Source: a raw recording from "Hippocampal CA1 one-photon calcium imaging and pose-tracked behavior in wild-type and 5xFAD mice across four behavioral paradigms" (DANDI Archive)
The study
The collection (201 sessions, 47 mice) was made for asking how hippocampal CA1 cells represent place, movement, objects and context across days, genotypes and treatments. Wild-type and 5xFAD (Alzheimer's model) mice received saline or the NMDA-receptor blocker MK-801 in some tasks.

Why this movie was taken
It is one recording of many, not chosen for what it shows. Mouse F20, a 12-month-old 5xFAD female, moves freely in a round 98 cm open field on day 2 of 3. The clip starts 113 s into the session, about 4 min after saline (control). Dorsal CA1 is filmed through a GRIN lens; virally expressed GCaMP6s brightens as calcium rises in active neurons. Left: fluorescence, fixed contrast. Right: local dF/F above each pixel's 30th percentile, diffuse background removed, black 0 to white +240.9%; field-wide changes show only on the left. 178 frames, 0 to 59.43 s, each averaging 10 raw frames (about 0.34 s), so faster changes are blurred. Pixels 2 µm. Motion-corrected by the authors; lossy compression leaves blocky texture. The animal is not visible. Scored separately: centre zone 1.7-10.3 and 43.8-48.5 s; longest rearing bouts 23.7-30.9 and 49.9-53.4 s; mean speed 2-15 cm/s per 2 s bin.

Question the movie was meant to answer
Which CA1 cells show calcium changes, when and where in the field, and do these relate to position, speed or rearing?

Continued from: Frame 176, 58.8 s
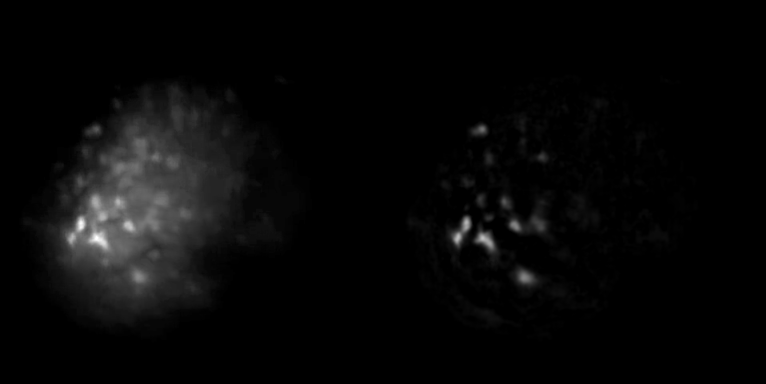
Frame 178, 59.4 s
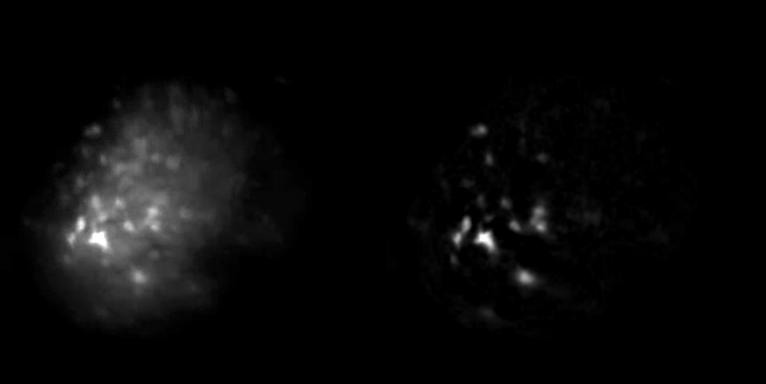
CA1 is still recruiting cells as the clip ends. The second wave strengthens and a further interior group switches on as a brief scored rear (58.1-58.9 s) finishes. The triangular source beside the lower compact cell climbs to saturation even in raw fluorescence by 59.4 s, so it is probably still firing. A faint strand running upward from it may be a calcium-filled dendrite, but its arms still do not distinguish one soma with dendrites from overlapping cells.

Further inside, a diffuse patch at 58.8 s brightens by 59.1 s and resolves into two compact peaks by 59.4 s, the upper gaining most. They are probably two neighbouring neurons, possibly with shared input, and the upper lies exactly where the interior soma fired at 14 and 20 s, so that cell has probably been re-engaged. The soma with the thin process dims meanwhile, and the lower source nearly holds, so this is not a field-wide change. A weak spot also emerges below the marginal pair.

Rearing is one candidate drive here, but place or movement tuning is equally plausible and untested: across this minute, neither centre crossings nor rearing alone explained the turnover.

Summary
CA1 pyramidal cells probably make up most of this population. Each fires in bursts, calcium enters the soma, and GCaMP6s reports it as a quick rise and slow decay. Over the minute a small active set was replaced every few seconds, while most cells stayed near baseline.

From 0 to 18.5 s, cells came on mainly one by one, through the first centre entry and exit. Near 20.1 s several separated cells rose within about a second. During the first long rear (23.7-30.9 s) recruitment was dense and staggered, led by upper cells and the dumbbell group, with marginal cells joining late. Marginal cells then dominated from 31.6 to 39.6 s, including a pair that saturated by about 36 s. Activity thinned around 43 s, and interior and lower cells followed during the second centre visit. The second long rear (49.9-53.4 s) was quiet, but new waves arose from 54.4 s to the end. Staggered onsets and independent neighbours suggest selective inputs rather than global excitation.

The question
The movie answers this partly. It shows clearly which cells changed and when: the frames at 0.0, 24.2, 30.9, 43.3 and 59.4 s show largely different active sets. It does not show the mouse's path, only scored zones, so place tuning is untested. Zone crossings did not explain the turnover: some cells rose before the centre crossings at 10.3 and 43.8 s, and many rose with no crossing. Rearing had no consistent effect. The first long bout accompanied dense recruitment, about three onsets per second against two overall; the second accompanied almost none, though both were mainly at the wall. Of the brief bouts, those at 16.9 and 21.4 s brought no clear onset, while those at 32.4 and 58.1 s fell among several. New cells followed both long rears within about a second, but that holds for most moments in the clip, so it is weak evidence for a response to descent. Mean speed did not predict the number of onsets per 2 s bin (rank correlation about -0.1), although single cells could still be speed-tuned. One animal and one minute cannot settle tuning, or any effect of genotype.

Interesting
1. The very bright upper marginal pair stayed raised from about 35 s to the end. Much of that length reflects its size: once below saturation both lobes fell smoothly, with time constants near 9-11 s, against a median near 6 s for events in this clip. A wild-type saline recording from the same collection also had many decays that slow. Slow clearance of a large calcium load therefore suffices; prolonged firing or amyloid-related hyperactivity remains a guess. Compare decays matched for amplitude in wild-type littermates, then map amyloid around these cells.

2. The soma strongest at 0.0 s and the lower source active at 59.4 s lie in the same place, nearly a minute apart, and the interior soma of 14 and 20 s also returned at the end. Each may have been re-engaged by a return to its place field. Their identities are likely, the cause a guess. Extract their footprints and align their events with tracked position over the whole session.

3. One isolated round soma fired in both centre visits (from about 4 s and from 43.3 s) and at no other time. It is the clearest candidate for a location preference, but among some eighty sources one or two such matches are expected by chance. My confidence is low with two visits. Test its event rate by position across the session against time-shifted data.

